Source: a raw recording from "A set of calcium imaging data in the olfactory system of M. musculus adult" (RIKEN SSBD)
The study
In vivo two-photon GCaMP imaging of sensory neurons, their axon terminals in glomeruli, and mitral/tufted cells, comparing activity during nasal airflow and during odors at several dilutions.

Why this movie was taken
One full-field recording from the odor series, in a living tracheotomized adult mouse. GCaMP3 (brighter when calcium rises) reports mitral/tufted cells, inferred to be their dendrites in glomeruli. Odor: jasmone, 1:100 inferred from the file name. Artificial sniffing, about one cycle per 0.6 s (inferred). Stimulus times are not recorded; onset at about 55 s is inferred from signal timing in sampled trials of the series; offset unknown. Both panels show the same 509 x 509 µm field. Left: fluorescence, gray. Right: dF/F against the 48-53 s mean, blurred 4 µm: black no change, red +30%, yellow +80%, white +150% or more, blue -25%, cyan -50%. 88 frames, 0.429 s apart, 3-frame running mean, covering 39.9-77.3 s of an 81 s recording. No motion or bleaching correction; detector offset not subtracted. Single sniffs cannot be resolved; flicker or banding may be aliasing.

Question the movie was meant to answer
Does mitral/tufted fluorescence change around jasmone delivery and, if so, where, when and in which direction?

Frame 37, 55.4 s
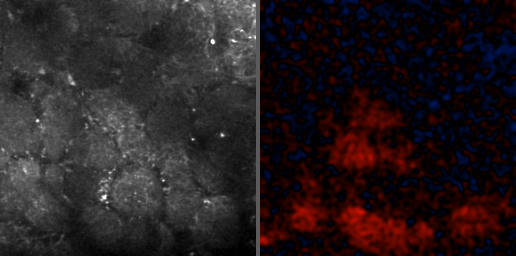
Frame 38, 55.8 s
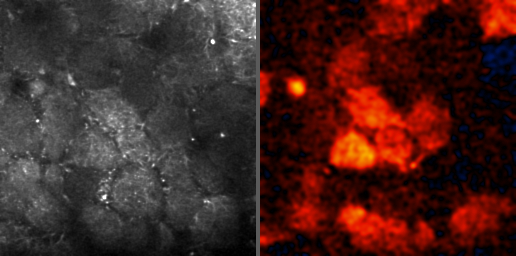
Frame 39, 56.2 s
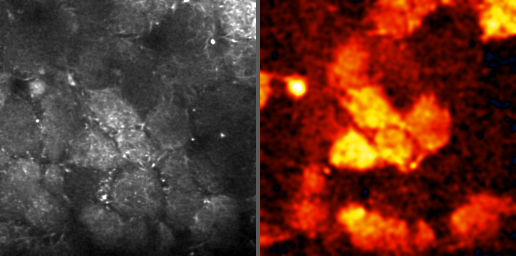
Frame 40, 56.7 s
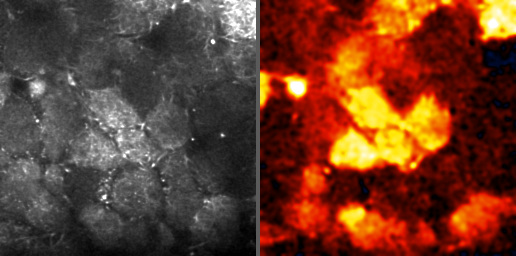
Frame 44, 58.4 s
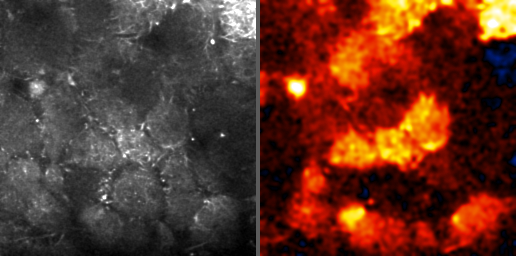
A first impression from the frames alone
One glomerulus responds twice, with a silent gap during the odor period. The tufts rise to about 66%, return to near baseline by 62.7 s while adjoining domains stay excited, then rise again from 70.0 s to about 20% and hold to the end, inside the same outline. High jasmone concentration may push the sensory axons into spike failure from which they recover as odor clears. A delayed offset response or release from inhibition would look similar. If spike failure is right, this glomerulus was strongly activated during its silence, and its quiet state would be misread as non-response in an average over the odor period.

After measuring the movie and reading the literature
One glomerulus fires, falls silent, then fires again
In all three recordings of one patch of one mouse's olfactory bulb, a single glomerulus responds briefly when jasmone arrives, goes quiet while neighbors stay active, and switches on again once the odor seems to end; the cause cannot be told from these movies.

A glomerulus is a ball of nerve endings where sensory neurons carrying one odorant receptor meet the bulb's output (mitral/tufted) neurons. The cause of what follows is untested: no movie here varies odor concentration or duration, omits the odor, or images the sensory axons.

What is seen is firm but narrow: 1 glomerulus, in 3 of 3 trials of one field. It brightens at odor onset, is near baseline by about 63 s while neighbors average +64 to +82%, and brightens again after the odor seems to end, staying up to the end of the clip. Peaks are +110 to +120%, gaps -6 to +6%, late levels +37 to +41%; the colour scale gives the reader's 66% and about 20%. A region drawn only from trial 1's early response gives the same result, as does subtracting light from the surround. Of about 200 active tiles per movie, 9 to 14 are two-phase and all lie in this glomerulus. Outline and internal texture match between phases. Drift, saturation and frame averaging cannot produce it.

The second rise starts about one second after the continuously active glomeruli begin to fall. That ties it to odor offset by inference; a fixed delay from onset remains possible.

The first reader proposed that axons fail under strong drive and recover as odor clears. The order of events fits. But the late plateau is flat while all five sustained regions are within 6% of baseline or below it, so recovery would need lingering jasmone that few receptors still sense. Trial timing does not behave like a simple concentration shift either, though that test is weak.

I lean, at about 45%, to suppression within the bulb followed by an OFF response. Such persistent OFF responses are published for this same kind of signal, with release from inhibition proposed (PMC13066794), and mitral cells occasionally show them (PMC4219419). Two results go against me: the gap is deepest when neighbors are least active, the wrong sign for simple lateral inhibition, and it falls below baseline in only one trial of three.

The paper behind the dataset was not found; its Supplementary Figure S4 may show these trials. OFF responses are known. What is left as possibly new is an ON and an OFF-like response in one glomerulus with a silent gap between them. Varying odor duration and dilution while imaging the axon terminals would decide.

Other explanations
1. Sensory-axon spike failure, or strong receptor adaptation, in a very sensitive glomerulus, recovering on residual jasmone (first reader's view): about 30%, of which spike failure itself about 20-25%. For: collapse after an early peak; recovery only after odor drive falls; a sticky odor could give a long plateau. Against: no input imaged, no dilution series; the plateau does not decay over the last 4 s while 5 of 5 sustained regions are near or below baseline; from trial 1 to 3 collapse gets slower (59.0, 59.1, 59.4 s) and recovery later (70.1, 70.6, 70.9 s), while a pure concentration shift should move these in opposite directions. The differences are about one frame or less, n = 3, so this is weak.
2. Jasmone inhibiting this receptor's neurons after initial excitation, with rebound at the periphery: about 10%. Not testable.
3. Airflow or valve change at odor offset driving an airflow-sensitive glomerulus: about 10%. Against: no two-phase tile outside this glomerulus. For: flow is unrecorded, no air-only movie.
4. Different dendrites overlying the same outline in the two phases: about 4%. Against: IoU 0.77-0.83, correlation 0.80-0.88.
5. Motion, focus, bleaching, saturation, scattered light, aliasing: about 1%. Against: checks.

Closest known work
Nearest: PMC13066794 (opened, passages). Same: two-photon imaging of mouse mitral/tufted dendrites in glomeruli, OFF activity lasting seconds, rebound after suppression and ON-to-OFF transitions discussed, release from inhibition proposed. Differs: awake, GCaMP6f, 5 s odors without jasmone, ON and OFF described as nearly mutually exclusive ensembles. Left as new: one glomerulus with both an ON and an OFF-like response separated by a silent gap during the odor, repeated in 3 of 3 trials; the passages read do not show that, but its figures were not seen.
PMC4219419 (opened): tufted cells phasic then weakly tonic, no off responses in almost 1000 external-tufted pairs; mitral cells occasionally show them. Cell bodies, not a two-phase glomerulus.
PMC3578271 (opened): juxtaglomerular OFF cells, proved by varying duration. Other cell type; shows the missing control.
PMC6397952 (opened): mitral/tufted cells signalling concentration decrements, sniff by sniff.
PMC8578712 (opened): mitral/tufted suppression mostly not from presynaptic inhibition.
PMC4585128 (opened): 30 s odor reduces later responses through the periphery; favors peripheral adaptation; no rebound in passages read.
PMC3610170 (opened): sniff bursts at offset can mimic off responses; sniffing here is thought to be artificial.
PMC9352350, PMC6175855, PMC5719977 (opened): no match in passages read. No mammalian spike-failure paper was returned by checks.

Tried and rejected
Artefacts: drift and saturation, surround light and overlapping structures, ROI circularity and ring subtraction: none explains it. Processing: the 3-frame mean blurs timing by about 0.4 s and cannot make a gap of roughly 6 s or more; dF/F scaling and black level change sizes, not the order or sign; a global alias of the sniff cycle should appear in other glomeruli, yet 0 two-phase tiles lie outside this one. The excerpt ends at 77.3 s, so how long the second phase lasts is unknown.
Results against my reading: gap depth versus neighbor activity has the wrong sign for simple lateral inhibition; below-baseline gap in only 1 of 3 trials. Against the reader's: flat plateau, mixed trial timing. Corrected from my first version: I wrote that most sustained regions end at or below baseline; late means at or below zero are 3/5, 4/5 and 2/5 in main, trial 1 and trial 2, the rest within +6%.

